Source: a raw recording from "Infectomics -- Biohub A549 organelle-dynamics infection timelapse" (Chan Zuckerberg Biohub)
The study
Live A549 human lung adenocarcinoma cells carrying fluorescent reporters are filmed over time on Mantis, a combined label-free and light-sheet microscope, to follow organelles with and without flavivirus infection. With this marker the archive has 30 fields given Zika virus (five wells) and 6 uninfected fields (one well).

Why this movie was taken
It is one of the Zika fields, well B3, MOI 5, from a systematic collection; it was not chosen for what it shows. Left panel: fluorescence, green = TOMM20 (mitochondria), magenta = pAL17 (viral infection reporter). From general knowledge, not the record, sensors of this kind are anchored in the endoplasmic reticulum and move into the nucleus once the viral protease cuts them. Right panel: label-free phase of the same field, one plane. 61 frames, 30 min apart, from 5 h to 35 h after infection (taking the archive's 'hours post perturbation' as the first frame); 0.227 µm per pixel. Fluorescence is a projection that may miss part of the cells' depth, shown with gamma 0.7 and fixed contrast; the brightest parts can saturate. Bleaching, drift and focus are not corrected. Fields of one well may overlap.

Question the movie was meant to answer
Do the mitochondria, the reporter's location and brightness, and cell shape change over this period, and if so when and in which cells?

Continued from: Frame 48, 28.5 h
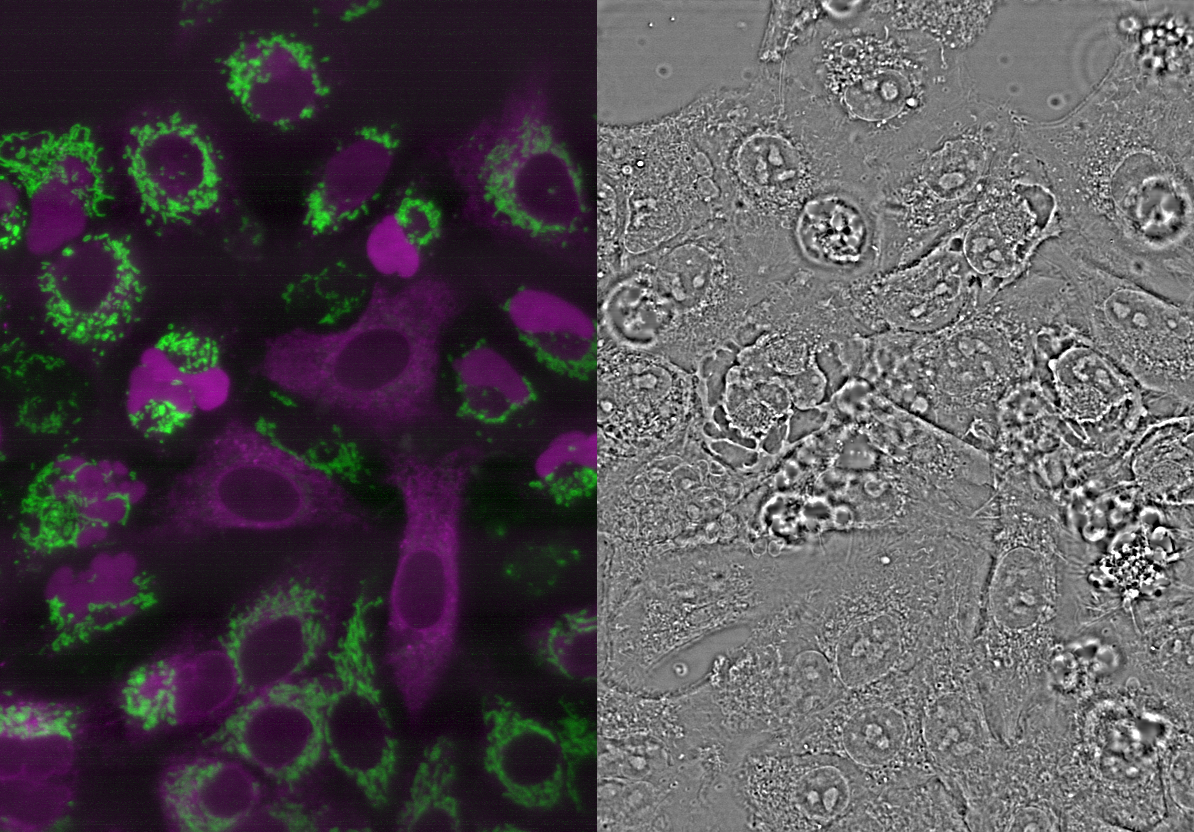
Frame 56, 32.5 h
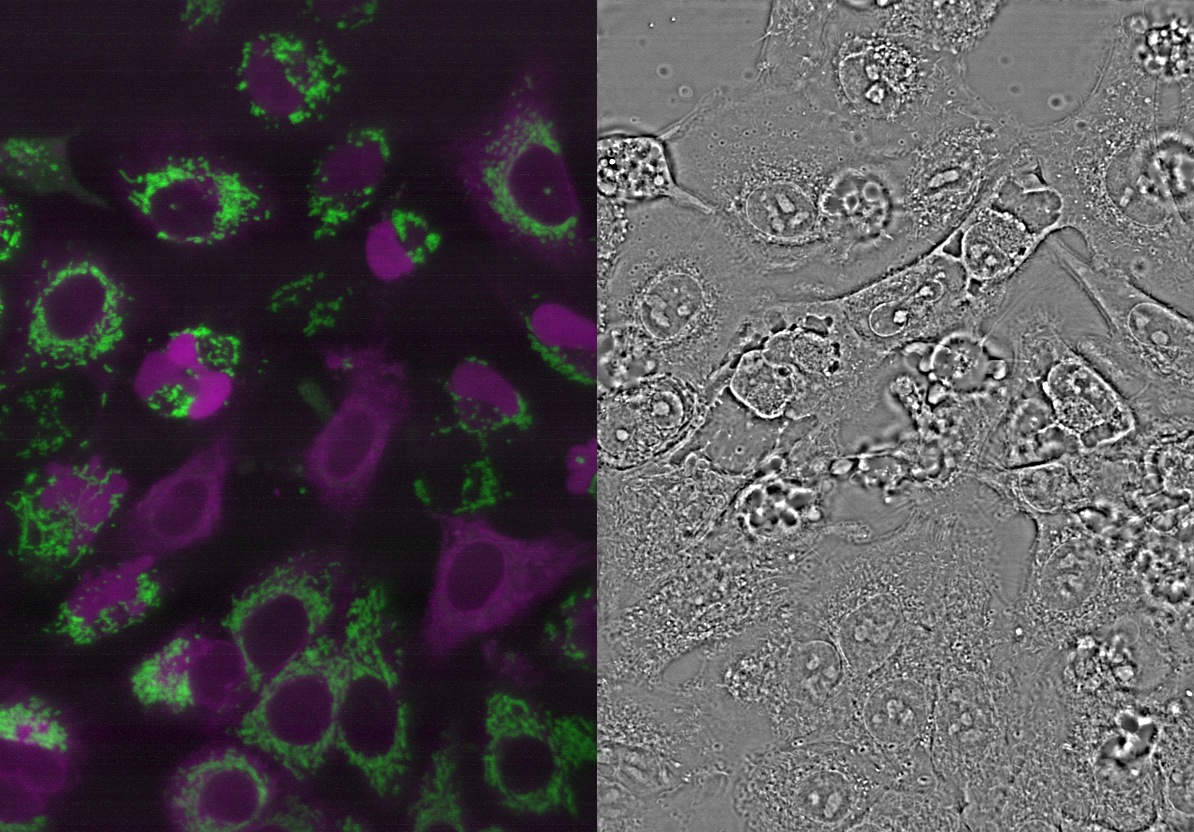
A reporter-rich cell dies while its lower neighbour completes mitosis, so death and proliferation still coexist late in this sheet. The central cell is spread at 29.0 h, contracts by 29.5 h and by 30.0 h has broken into pAL17-positive beads, resembling apoptotic bodies. Its nucleus was still reporter-poor at 29.0 h, so in this cell no nuclear translocation preceded death. The upper-left cell lost between 29.0 and 29.5 h is the opposite case: its reporter had been concentrated in the nucleus for many hours.

The neighbour is flat at 30.5 h. By 31.0 h it has rounded up, with pAL17 around a dark slit, probably a metaphase plate. By 31.5 h it has two daughters, one beside the dead cell's remains. Their nuclei stay darker than cytoplasm, like the parent's. Post-mitotic refilling therefore seems to follow the parent's state, probably because reporter here stays uncut and ER-anchored.

The two upper daughters of the 19.5 h division complete their shift, both at a ratio of about 2 by 31.0 h.

Between the overlapping sister nuclei, pAL17 surrounds a round gap at about 29.5-31.5 h, matching a sharp ring in phase. A vacuole or cytoplasmic pocket could explain it. Lower-group networks remain intact.

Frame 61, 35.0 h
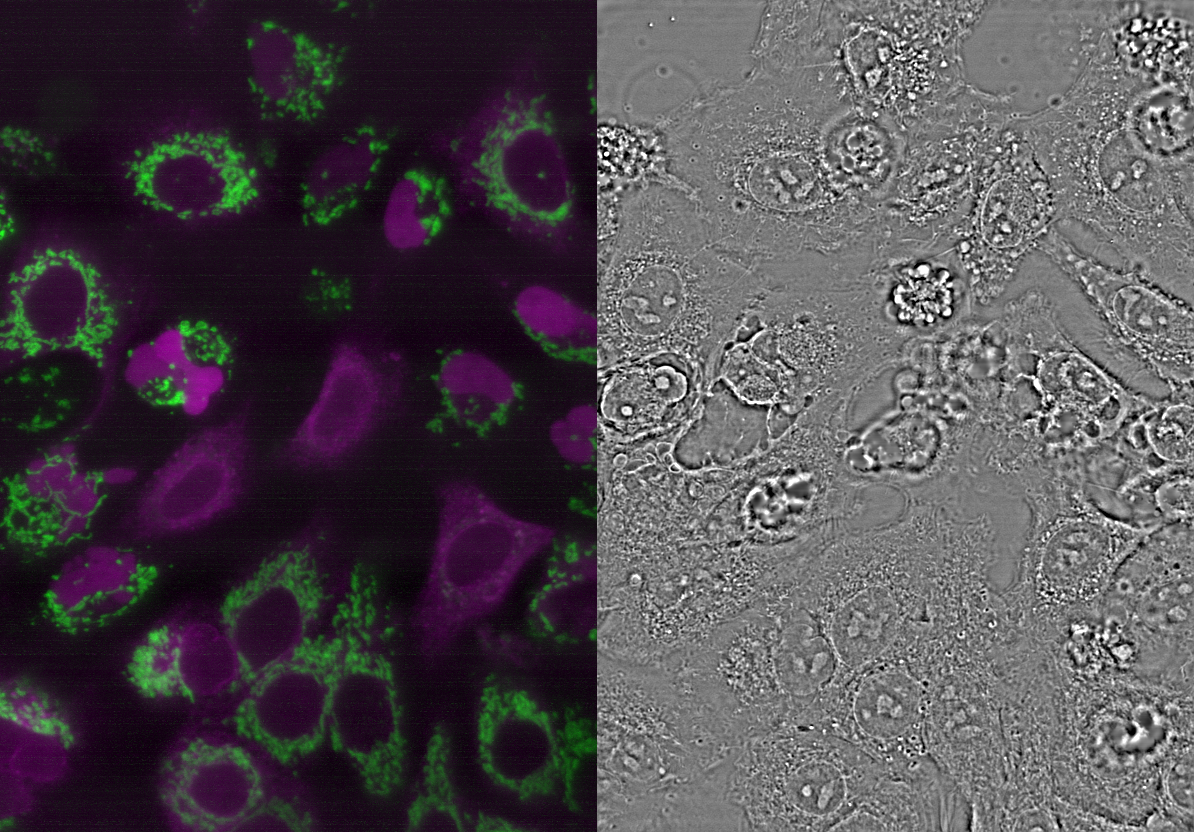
Death continues to the end of the movie. A cell with almost no pAL17 is flat and elongated at 33.0 h, blebs by 33.5 h and is a beaded ball by 34.0 h, as its filamentous mitochondria contract into a small, dim TOMM20 patch. The contracted cell at the upper left loses its diffuse signal and tail by 33.5 h, probably through membrane failure. The reporter-poor cell with ringed mitochondria instead moves rightward, apparently alive.

The two recent daughters spread, but about 3.5 h after division their nuclei still lack strong pAL17 while the nuclear rim stays bright. This supports an ER-anchored, largely uncut pool. The two overlapping sister nuclei still wrap around their mitochondrial caps, and a neighbouring lobed nucleus gains a small reporter-filled protrusion from 33.5 h, perhaps a bleb under mechanical stress.

Over 30 h, reporter shifts into the nucleus in many upper and central cells, at different times, while the lower group keeps dark, rimmed nuclei and networks. Uninfected fields of this experiment end nearly confluent, with nuclei mostly darker than their cytoplasm, few remnants and no comparable lobing. Asynchronous Zika protease activity followed by cytopathic effect is therefore the best reading, although the uninfected fields come from one well.

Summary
A549 cells keep TOMM20-marked mitochondria in networks around the nucleus. The pAL17 sensor, if it is the usual type, should leave the ER for the nucleus once viral protease cuts it. From 5 to about 20 h the sheet kept cycling: cells rounded, scattered their mitochondria, divided and re-spread within about an hour (8.5-10.0 h, for example).

Reporter moved into the nucleus cell by cell. At 5.0-8.5 h diffuse nuclear signal with cytoplasmic haze and puncta was baseline, as in uninfected fields. From about 10 h, at least seven upper and central cells shifted together, reaching about twice the cytoplasmic level by 13.5 h and more later. Others followed: the vacuolated cell at 20-24.5 h and two upper daughters at 25-31 h. The lower group never shifted. In uninfected fields nuclei mostly stayed darker than their cytoplasm throughout.

A first cell died at 17.5-18.0 h. Deaths became frequent from 20-22 h and continued to the end, usually by abrupt blebbing, while division continued until 31.5 h.

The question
Yes, in a subset. Reporter location changes mainly between 10 and 13.5 h in upper and central cells, later in a few others, and not in the lower group. Overall brightness falls, but it falls in uninfected fields too, so fading is not a sign of infection. Mitochondria collapse in dying cells and clump into caps or rings beside deformed nuclei; several upper cells hold sparse fragments by 35.0 h, while lower networks persist. Milder shortening also occurs without virus, and some cells were already clumped at 5.0 h. Cell shape changes through mitosis throughout, and through death mostly from 20 h. A second Zika well shows the same nuclear filling and deaths; two uninfected fields, both from one well, show neither. Zika is therefore the likely cause, without an independent infection marker.

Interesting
1. Lobed and dented nuclei are almost all reporter-filled. The most lobed ones descend from two divisions, at about 12.0 and 17.5 h, and one was scalloped within an hour of reforming. Faulty mitosis, reported for Zika in neural progenitors (PMC9093132), or one-sided replication vesicles pressing on the nucleus (PMC13288479, in A549 cells) could explain this. Moderate confidence in the association, low in the cause. Test by staining dsRNA, NS3 and lamin, with a live chromatin marker.

2. Daughters tend to inherit the parent's reporter state. Reporter-filled parents gave daughters that refilled within about an hour (12.5 and 17.5 h pairs); dark-nucleated parents gave dark daughters (10.5, 19.5 and 31.5 h pairs), and the 19.5 h pair shifted only 6-10 h later. Cut, soluble reporter can re-enter while anchored reporter cannot. Moderate confidence. Test with a cleavage-resistant sensor, a protease inhibitor and immunoblots.

3. Translocation usually preceded death where reporter allowed a judgement: at least seven cells that died had reporter-filled nuclei, and the vacuolated cell shifted a few hours before blebbing. Two reporter-rich cells, including the central one at 29.0-30.0 h, died with dark nuclei, and almost reporter-free cells could not be judged. An insensitive sensor or bystander death could explain the exceptions. Test with caspase reporters and viral staining after filming.

